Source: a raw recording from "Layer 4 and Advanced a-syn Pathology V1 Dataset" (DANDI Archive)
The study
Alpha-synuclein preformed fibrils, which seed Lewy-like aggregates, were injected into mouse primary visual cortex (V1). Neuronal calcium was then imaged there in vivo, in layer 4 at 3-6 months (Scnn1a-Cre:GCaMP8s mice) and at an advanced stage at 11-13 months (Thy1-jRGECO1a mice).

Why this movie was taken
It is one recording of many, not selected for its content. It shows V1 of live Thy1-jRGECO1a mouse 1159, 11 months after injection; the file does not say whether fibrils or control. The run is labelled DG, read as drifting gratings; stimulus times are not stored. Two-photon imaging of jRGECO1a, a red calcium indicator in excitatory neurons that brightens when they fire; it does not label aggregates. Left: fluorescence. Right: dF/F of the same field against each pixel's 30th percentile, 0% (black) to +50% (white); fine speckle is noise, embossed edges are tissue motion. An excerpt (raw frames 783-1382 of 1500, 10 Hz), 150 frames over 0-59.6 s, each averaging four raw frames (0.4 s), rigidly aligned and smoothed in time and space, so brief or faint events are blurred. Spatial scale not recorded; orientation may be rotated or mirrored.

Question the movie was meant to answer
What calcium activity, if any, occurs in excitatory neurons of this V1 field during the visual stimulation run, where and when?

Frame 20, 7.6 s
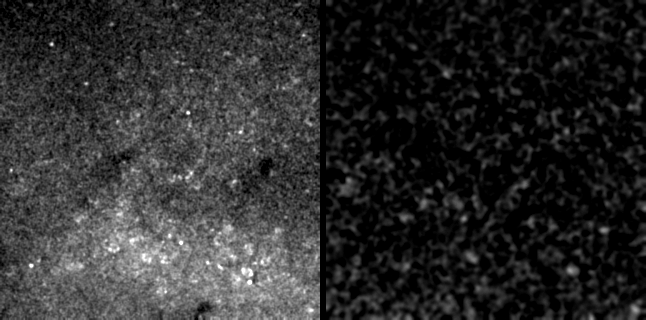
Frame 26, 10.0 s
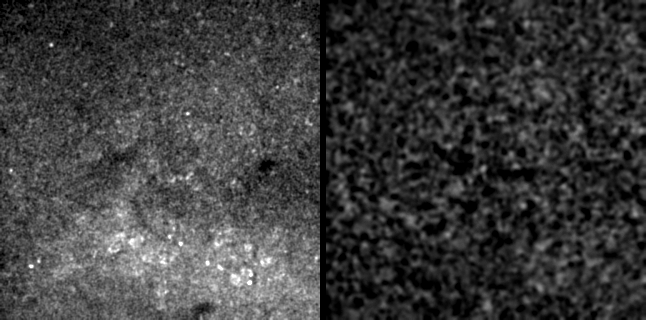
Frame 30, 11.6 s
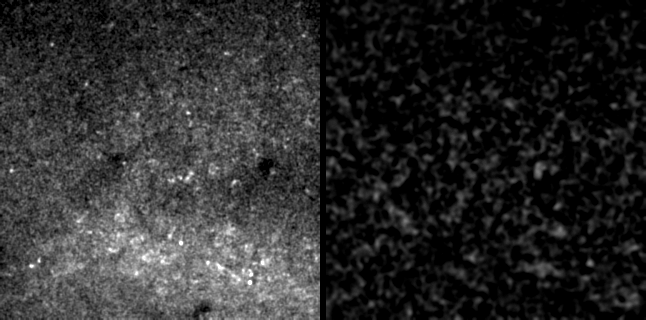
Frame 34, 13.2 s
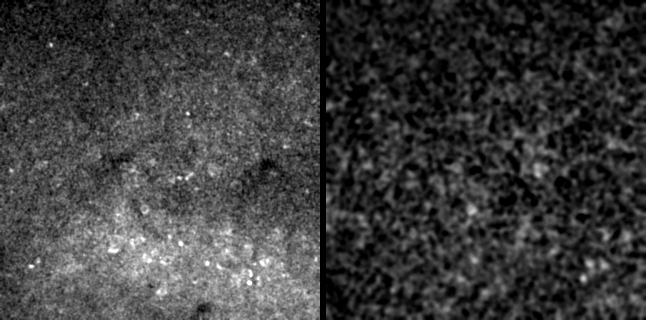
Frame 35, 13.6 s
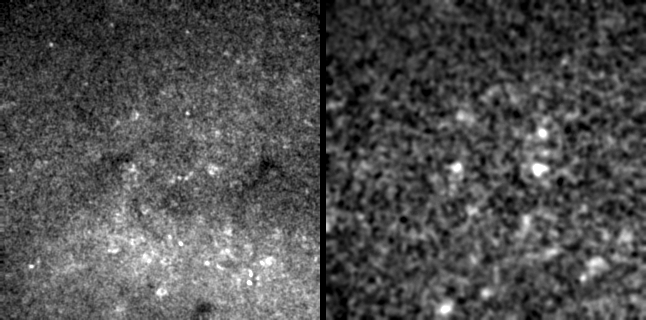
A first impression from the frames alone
Cluster neurons fire at a preferred phase of the 4 s diffuse cycle and skip whole cycles. Pooling the notes by cell gives a pattern they do not state. The ring-shaped soma begins firing near 6.4, 38.4 and 58.4 s, so the gaps are 32 and 20 s. The neighbour that led the 30 s pair is raised near 2.4, 14.0-14.4, 29.6-30.4, 34.4 and 46.4 s. The neuron active at the start is raised near 10.4, 18.8, 30.4 and 50.4 s. Nearly all these times fall about 1.6-2.8 s into the 4.0 s cycle, at or just after the diffuse maximum. Inference: these may be grating-driven cells that respond on some presentations only, as orientation tuning or unreliable responses would produce. This goes beyond the summary, which called single-cell locking inconclusive. Cautions: the starting neuron breaks the pattern at 0.0 and 5.6 s, the diffuse peak adds a pedestal, the cells were picked after viewing, and the noted times come from a subset of frames.

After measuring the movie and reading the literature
Some visual neurons pulse on selected four-second cycles
In mouse visual cortex, one of three picked neurons clearly, and a second probably, flashes at one moment of a 4-second cycle on only about a third of cycles; the same beat appears in all three visual-stimulation movies and in none of three without stimulation, so the stimulus probably drives it.

The first reader proposed that three neighbouring neurons fire at one phase of a 4 s cycle and skip whole cycles, perhaps driven by gratings. The deciding tests, against stored stimulus times and orientations and over the full recording, cannot be run. Within the excerpt, one of the three is clearly locked, one probably, and one not.

After local neuropil subtraction, the ring-shaped soma peaks on 5 of 15 cycles, always 2.4-3.2 s into the cycle. Its 4 s power survives full neuropil regression and correction over 59 ROIs (p=0.0015). The leader of the 30 s pair peaks on 5 of 15 cycles at a lenient threshold, at 2.0-2.8 s, but regression roughly halves its 4 s power and its corrected p is 0.093. The neuron active at the start is not locked (p=0.37). One unpicked ROI passes, on 4 of 15 cycles. Other neurons do not share a narrow phase: 43% of their events fall in the reader's window, 40% expected.

The better evidence is across movies. The 4.0 s rhythm is present in 3 of 3 grating movies and 0 of 3 spontaneous ones, both as diffuse signal and after local background removal. With neuropil regressed out, 14 of 179 ROIs lock in grating movies and 0 of 180 in spontaneous ones; 12 of the 14 have consistent peak phase. All are different mice, and only one spontaneous movie uses this indicator.

Several measurements are less favourable. In mouse 1165 pooled event times favour 5.0 s. In the main movie the diffuse maximum wanders from cycle to cycle. The three grating movies' similar phase from recording start could be chance (p=0.19). Two static bright spots keep small 4 s residues, and mouse 1232's dim areas allow a partial light leak.

Artefacts do not readily explain the ring cell. Measured motion has little 4 s power, and a light leak would not select one soma on one third of cycles. Frame averaging is common to all six movies, three of which lack the rhythm.

What is seen is phase-locked firing with gaps. That the stimulus causes it is a strong inference. Why cycles are skipped is untested: tuning, unreliability or state all fit, and a repeating direction order was not found across ROIs. Selective grating responses in Thy1-jRGECO1a mice are already published (PMC6181368). No source paper was found. This is most likely ordinary visual physiology; the by-product is a recovered 4.0 s stimulus period. Nothing can be said about fibrils.

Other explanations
1. Diffuse pedestal in the somata. Ring: against, power 0.285 after regression, and cycle responses do not follow neuropil (r=-0.23). Pair: partial contribution likely, power falls to 0.178, r=0.37. Probability 0.05 ring, 0.15 pair, as full explanation.
2. Display light leak or laser fluctuation. In the main movie relative amplitude is flat with brightness (2.05-2.5%), unlike an additive leak; a multiplicative change would also be flat, so this does not exclude laser fluctuation. In mouse 1232 dim areas have larger relative amplitude (4.2% against 2.1%), so a partial leak there is possible. Neither gives soma-local events on selected cycles. Probability 0.1 as a contributor to the diffuse signal, 0.03 for the somata.
3. Motion. Shift SD about 0.12 px, 4-s power 0.03-0.04; but similarity to the mean image correlates with brightness at r=-0.62 (4-s power 0.03), so small focus changes are not fully excluded. Probability 0.03.
4. Chance in picked cells. Ring: corrected p=0.0015. Pair: 0.093. Starting cell: chance is adequate. Probability 0.02, 0.15, 0.8.
5. Fixed 16 or 32 s direction order. Came out against: lag 4 and 8 z=-1.6 and 0.1 across 60 ROIs. The two cells alone give p=0.07-0.08, prompted by the data. A shuffled order is untestable.
6. Fibril-related unreliability. Untestable: injection identity and control mice are not given.

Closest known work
Nearest: PMC6181368 (opened, matched passages). Thy1-jRGECO1a mice, two-photon V1, drifting gratings in 8 directions; the Fig 3 caption describes single-trial and mean responses of three neurons by direction. Same: mouse type, indicator, area, somatic grating responses. Differs: known stimulus, no fibrils. Left as new: only the recovered 4.0 s stimulus period of this undocumented dataset, not a biological result.
PMC7092962 (opened, matched passages): about 50% of superficial layer 2/3 V1 neurons respond to gratings, with selective tuning. Differs: OGB-1, no pathology. It had no matched text on trial reliability.
PMC8643497 (opened): cortical calcium imaging after striatal alpha-synuclein seeding; grating and visual-cortex terms matched only in references.
PMC7018721 (abstract only): sparse, variable V1 responses to natural images.

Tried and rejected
- First ROI placement merged starting and ring somata; discarded and re-measured with separate masks.
- Fixed 16 or 32 s direction order: not supported. The lag-1 excess also occurs in spontaneous movies, so it is slow activity.
- Shared cycle amplitudes across grating mice: r=-0.15, 0.24, 0.35, inconclusive.
- Alignment to recording start as proof of a trigger: dropped, p=0.19, although mouse 1165 peaks at the same 1.25 s in 11 of 14 cycles.
- Field-wide phase at 1.6-2.8 s: rejected, 43% against 40%.
- Processing: ten output frames make exactly 4.0 s, so averaging could be suspected, but six movies share the four-frame averaging and three show no 4 s signal. The 0.4 s averaging and, in the main movie, 1-2-1 smoothing blur onsets and peak times; only 15 cycles are in the excerpt; the raw 1500 frames were not available, so the first reader's full-recording test could not be run.

